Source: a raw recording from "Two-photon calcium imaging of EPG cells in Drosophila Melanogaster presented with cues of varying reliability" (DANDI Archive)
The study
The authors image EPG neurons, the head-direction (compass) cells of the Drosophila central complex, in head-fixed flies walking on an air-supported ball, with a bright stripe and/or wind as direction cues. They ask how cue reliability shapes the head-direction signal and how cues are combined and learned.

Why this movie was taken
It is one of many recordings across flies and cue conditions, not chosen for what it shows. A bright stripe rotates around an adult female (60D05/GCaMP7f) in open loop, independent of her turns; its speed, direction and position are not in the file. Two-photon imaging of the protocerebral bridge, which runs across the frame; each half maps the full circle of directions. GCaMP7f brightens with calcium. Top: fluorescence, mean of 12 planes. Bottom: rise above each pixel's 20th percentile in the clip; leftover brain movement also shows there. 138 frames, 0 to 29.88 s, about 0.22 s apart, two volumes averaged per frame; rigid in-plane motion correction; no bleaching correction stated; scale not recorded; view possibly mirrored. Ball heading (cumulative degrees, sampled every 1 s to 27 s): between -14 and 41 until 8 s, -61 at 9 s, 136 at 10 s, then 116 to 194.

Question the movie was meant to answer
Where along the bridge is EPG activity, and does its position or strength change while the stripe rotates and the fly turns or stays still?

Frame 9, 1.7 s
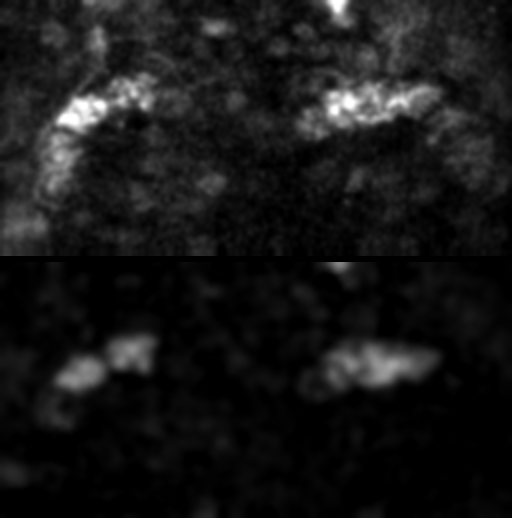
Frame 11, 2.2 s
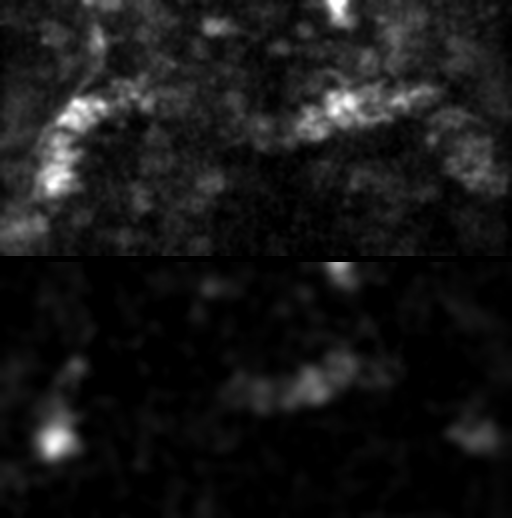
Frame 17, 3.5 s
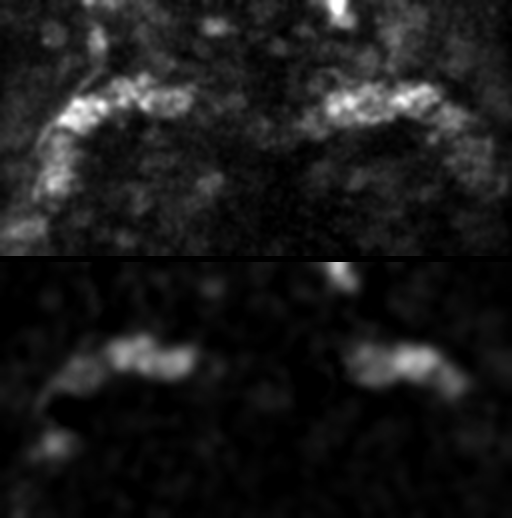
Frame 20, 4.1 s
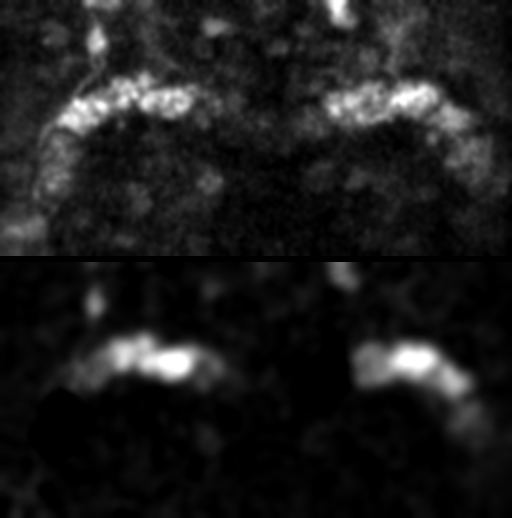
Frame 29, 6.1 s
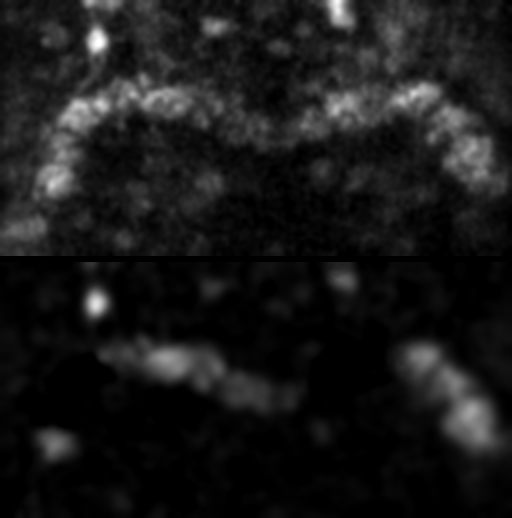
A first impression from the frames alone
The bump is pulled about every 1.9 s to the same bridge site, before and after a large ball turn. Seen: the tip pattern returns near 0.7, 2.4, 6.5-6.8, 9.8-10.0, 12.0, 13.7-14.4, 15.7-16.1, 17.9, 19.6, 21.4, 23.8 and 29.0 s. Most visits fit a spacing of about 1.9 s or a multiple of it, though some are weak or missing. Between visits the bump usually goes out and back and does not circle. The site is the same before and after the 197 degree difference in ball heading at 9-10 s, and while ball heading is constant. Inference: the pull is fixed to an external or retinal cue, probably one phase of the stripe's revolution, and not to the integrated heading. A full rotation of the stripe producing only one favoured location suggests a visual map strong for one stripe position and weak for the rest. An internal oscillation is not excluded.

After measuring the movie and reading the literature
Fly's compass rocks with stripe, rarely circling
In one 30-second recording of one fly, the brain's compass signal rocked back and forth about every 1.9 seconds, most likely in time with a circling stripe, and rarely if ever went full circle, whereas in two other flies it often did.

The decisive tests, bump against stripe angle, darkness and reversed rotation, cannot be run from these files. A held-out test also went against the first reader's idea of one favoured site: the best fit chose the opposite end of the same axis, half a turn later. What remains is a rocking compass.

A fly's compass is a bump of activity that holds her heading. Here the lateral tip, medial bridge and far lateral end brighten together, in antiphase with both middles, as expected of one bump seen in repeated maps. The rhythm is 1.89 s and well above noise at a period fixed from another fly. Its direction and timing, learned from one half of the movie, predict the bump's displacement in 15 of 15 cycles of the other half, with five choices of baseline. Timing is nearly the same before and after the large turn and while the ball turns little.

The pull does not always capture the bump. At 3.5-9.3 s and after 26.5 s it stays on the far side, and the tip itself brightens on schedule in 13 of 16 cycles. A slower signal adds to the rhythm.

Comparison points to the stripe. Two other flies show 1.90 and 1.94 s; one shows 3.81 s in another recording; this fly shows about 5.5 s in hers, less securely; a closed-loop fly shows none. The Methods list 180 and 90 degrees per second, close to 1.9 and 3.8 s.

The bump made 0 or 1 full circuits in 15 cycles with four baselines, 5 with the fifth; two other flies at this speed made 9-11 and 5-8 of 15. In this fly's other movie the count was 0 to 3 of 5, so I claim rocking for one movie, not as a trait. A weak map, an uneven map and two opposed favoured places remain open.

Could processing produce it? Averaging two volumes to 0.22 s leaves nearly nine frames a cycle, enough for the rhythm; but between 2 and 8 steps exceed 135 degrees, so their direction is uncertain, and the circuit count depends on baseline. Averaging 12 planes and in-plane correction leave depth motion possible, but background lacks the rhythm and bridge parts move in antiphase. The 30 s excerpt holds about 16 revolutions.

Fisher and colleagues already measured graded bump-cue coupling under a rotating bar and altered it through dopamine neurons. The source's Extended Data Fig. 7 was not visible. This is a clear example of a known kind.

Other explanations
1. Two opposed favoured places: ROI phases fall in two nearly flat steps about half a cycle apart, and the held-out fit chose the side opposite the tip. Against: half-cycle positions vary. About 25%. A form of uneven map, so it overlaps the best explanation.
2. Uniform map, stripe too fast for this fly's network (low-pass): other flies circle at this speed, but weak uniform input would look similar. About 30%.
3. Internal oscillation: period differs between recordings of the same fly and is absent in closed loop. Not tested in darkness. About 2%.
4. Rocking of the fly herself: rhythm persists when ball heading is nearly constant, but 1 Hz heading cannot show 0.53 Hz turning. About 5%.
5. Brain motion, brightness or processing: see full report; about 1% for the rhythm, about 15% for the lack of full circuits, since the count depends on the baseline.

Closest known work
PMC9729112 (opened by passages), Fisher et al. 2022, is nearest. Same: GCaMP7f in EPG cells, bar rotated in open loop; how well the bump follows is graded, raised by ExR2 activation and lowered by ExR2 silencing. Differs: about 18 deg/s, ellipsoid body. Left as new: only the example of rocking at the stripe's period at high speed; not seen in the passages read, and its example heatmaps were not viewed.
PMC12321575 (opened), the source. Same stimulus and individual differences; pattern not described in the text read.
PMC12724720 (opened by passages): ER-to-EPG plasticity framework; the imaging found was closed loop and darkness.
PMC11446847 (title and abstract only): ER visual connectome.

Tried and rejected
Unwhitened spectral search on the tip (p=0.33) was replaced by a test at a period fixed from another fly and by a whitened search. The 15-of-16 count used a visit phase from the same data and is replaced by the held-out 15 of 15. The earlier statement that this fly's other movie also never circles depended on mean-subtraction and is withdrawn. The 200 deg/s setting (1.8 s, or 1.71 s with the 5% offset): power at 1.71 s is at noise. Site alignment between the fly's two movies was not tried because stripe angle is missing.

